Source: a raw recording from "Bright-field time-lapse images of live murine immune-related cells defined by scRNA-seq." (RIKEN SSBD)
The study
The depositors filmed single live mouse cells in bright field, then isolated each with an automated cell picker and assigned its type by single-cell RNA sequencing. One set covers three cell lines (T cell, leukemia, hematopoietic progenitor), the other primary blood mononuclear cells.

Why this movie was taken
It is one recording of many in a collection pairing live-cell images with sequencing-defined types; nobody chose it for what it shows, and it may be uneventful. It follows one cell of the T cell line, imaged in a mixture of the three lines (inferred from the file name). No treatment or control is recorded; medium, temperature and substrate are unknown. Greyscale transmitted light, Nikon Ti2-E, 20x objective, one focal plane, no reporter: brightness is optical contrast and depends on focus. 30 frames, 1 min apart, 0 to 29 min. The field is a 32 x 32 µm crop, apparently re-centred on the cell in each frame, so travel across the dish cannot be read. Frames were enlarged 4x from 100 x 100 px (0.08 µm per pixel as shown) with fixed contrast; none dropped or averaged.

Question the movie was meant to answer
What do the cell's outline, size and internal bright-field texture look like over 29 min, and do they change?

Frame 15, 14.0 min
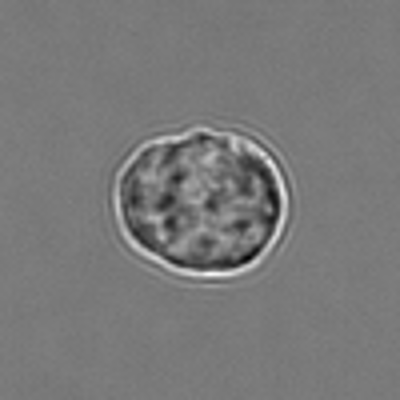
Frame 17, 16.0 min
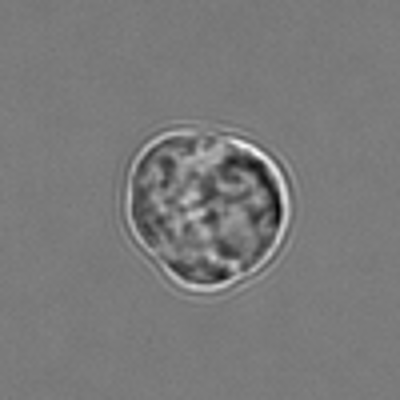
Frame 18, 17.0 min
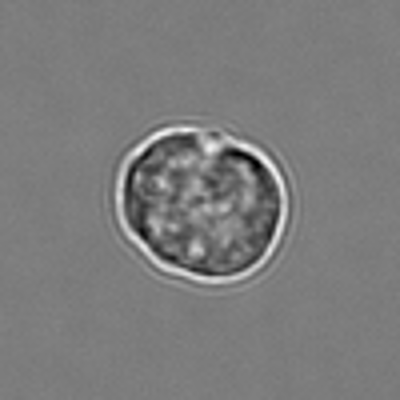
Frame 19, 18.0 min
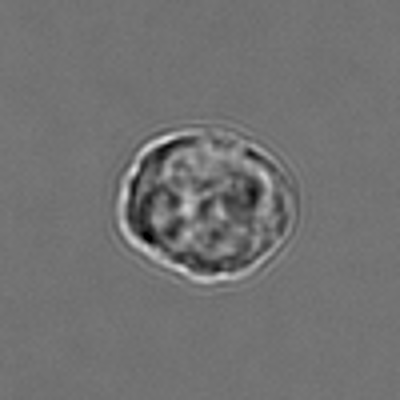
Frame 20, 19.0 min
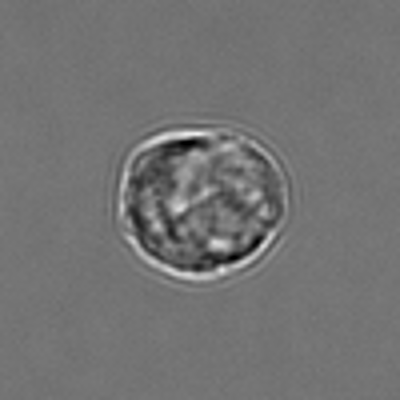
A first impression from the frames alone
The cell seems to shunt cytoplasm back and forth along one axis, with a lobe forming twice at the same pole. Seen: at 14 min a small peak stands at one pole. At 15 min it is a notch and the opposite pole comes to a point, and at 16 min that pole carries a broad lobe while the first pole is a gap in the rim. At 20 min the lobe pole is pointed again. It passes through a broken, weak edge at 21 to 22 min and forms a second broad lobe at 23 min; at 24 min a notch with a fold appears at the first pole again. The notes treat the 16 and 23 min lobes as separate events and do not connect them by site. Known: lymphoblasts whose microtubules have been removed show periodic cortical oscillations in which a contracted zone drives cytoplasm from one side to the other. Inference: this untreated cell may do a weaker or slower version, or one minute sampling may alias a faster oscillation. Two cycles cannot establish periodicity, and rolling could bring different membrane to the same side.

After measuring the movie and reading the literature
A T cell's two ends bulge in opposition
In one of six filmed blood-type cells, small bulges at the top and bottom tended to oppose each other once whole-cell stretching was subtracted, but the shifts are only a fifth of a micrometre, show no rhythm and do not establish that cytoplasm is pushed back and forth.

First, what is missing or against the claim. Cytoplasmic flow, cortex labels and membrane identity cannot be tested in one bright-field plane; rolling could not be measured. Periodicity was tested and not found. In the reader's own window opposition is not significant across axes (p = 0.71; p = 0.062 for the named axis).

A rounded lymphoid cell is shaped by its actomyosin cortex, which bulges and dents as tension fluctuates (established; PMC7028084; PMC4328143). The question is whether this cell does so in an organised way, shunting its content between two poles.

Seen: two bottom lobes at 16 and 23 min on the same image side, 2 of 2 confirmed. The top is sunken at 16 min (-0.28 um) but level at 23 min (0.00 um), so 1 of 2 lobes is opposed; my earlier statement that the top is raised was a measurement bias. During 14-24 min the antisymmetric signal favours the bottom in 9 of 11 frames, with a two-minute switch: one interruption, not a back-and-forth cycle.

Raw top and bottom radii move together (+0.66), because the commonest change is elongation. Removing elongation reverses the picture: -0.80 over 30 frames, beyond rotated-frame chance even after searching all axes (p = 0.003) and with block-rotated nulls. None of 5 other cells shows this in the same test, though two show it in frame-to-frame differences. The first reader's refutation condition, no anticorrelation beyond chance, is therefore not met for the whole movie. The signal is at most about 0.2 um, below one original pixel, and comes from modes 3-6. It was one of several tests tried, and uneven rim contrast could contribute.

Against organisation: of 50 lobes at all angles in this cell, 21 face a raised pole and 13 a sunken one; return to the same axis after 7 min occurs in 6 of 44, below the null of 10. Lobes are scattered, and a sister cell, plate15_92, deforms more.

Best reading: ordinary cortical fluctuation with a weak vertical bias, about 65%; short-lived reorienting polarity, 17%; true shuttling, weak or aliased by the one-minute sampling, 10%. Shunts of 0.3 um would be detected only 29% of the time, so weak ones are not excluded. The crop's re-centring hides movement across the dish and one focal plane hides bulges above or below, but neither alone makes lobes. The record reports none of this; the recalled lymphoblast oscillation paper could not be opened. Claims apply to this one cell.

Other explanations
(a) Short-lived polarity that reorients, about 17%. For: outline favours the top in most of 4-11 min, the bottom at 14-20 min; top flat or notched at 14-20 min. Against: flattest site only weakly clustered (resultant 0.32); frame-to-frame differences carry the opposition too, so slow drift is not all of it.
(b) Weak or time-aliased shuttling along one axis, about 10%. For: opposition beyond chance over the movie on the named axis; 16 min opposed. Against: window alone p = 0.062 for the axis and 0.71 over axes; no period; 23 min not opposed; no lobe excess at 7 min; interior flow not measured.
(c) Rolling carrying other membrane to the same side, about 4% as sole cause; not excluded, because interior registration is too poor (best r 0.09-0.41).
(d) Focus, edge shading or re-centring, about 4% as sole cause. Centroid referencing and mode filtering force some anticorrelation, but nulls had the same treatment; uneven rim contrast on one side can bias sub-pixel edges and could contribute to a 0.1-0.2 um signal.

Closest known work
Nearest opened: PMC7028084 (passages only), Arp3-knockdown primary mouse CD8 T cells round up and bleb with transient balloon-like protrusions. Same: transient bulges on rounded mouse T cells. Differs: knockdown, F-actin reporter, motile cells on collagen or well bottom.
PMC4328143 (opened, passages only): zebrafish progenitors in suspension, blebbing treated as random cortical contractility fluctuation that can switch to stable polarity. Same: unattached cells, random bulges. Differs: species, LPA, labelled myosin.
PMC5532237 (opened, passages only): Dictyostelium bleb sites predicted from contour shape.
Left as new: only a sub-pixel top-bottom bias in one untreated T-line cell. The microtubule-free lymphoblast oscillation the first reader recalls (I recall Bornens and colleagues, 1989) was not found and my guessed id was not open: an unverified lead.

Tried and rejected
Threshold mask leaked at weak rims; replaced by a circular dynamic-programming contour. Raw pole correlation is dominated by elongation and was not a fair test; the odd component (axis concentration p = 0.11 in the window) and the elongation-free correlation were added. Maximum-in-sector prominence was replaced by sector means because it hid the opposed top at 16 min. other3's formally low axis concentration p is attributed to its one-sided edge shading. Interior rotation tracking failed. The lobe recurrence count in a check treats opposite ends of an axis as one, so it cannot separate same from opposite pole. Two last searches were refused for quota.

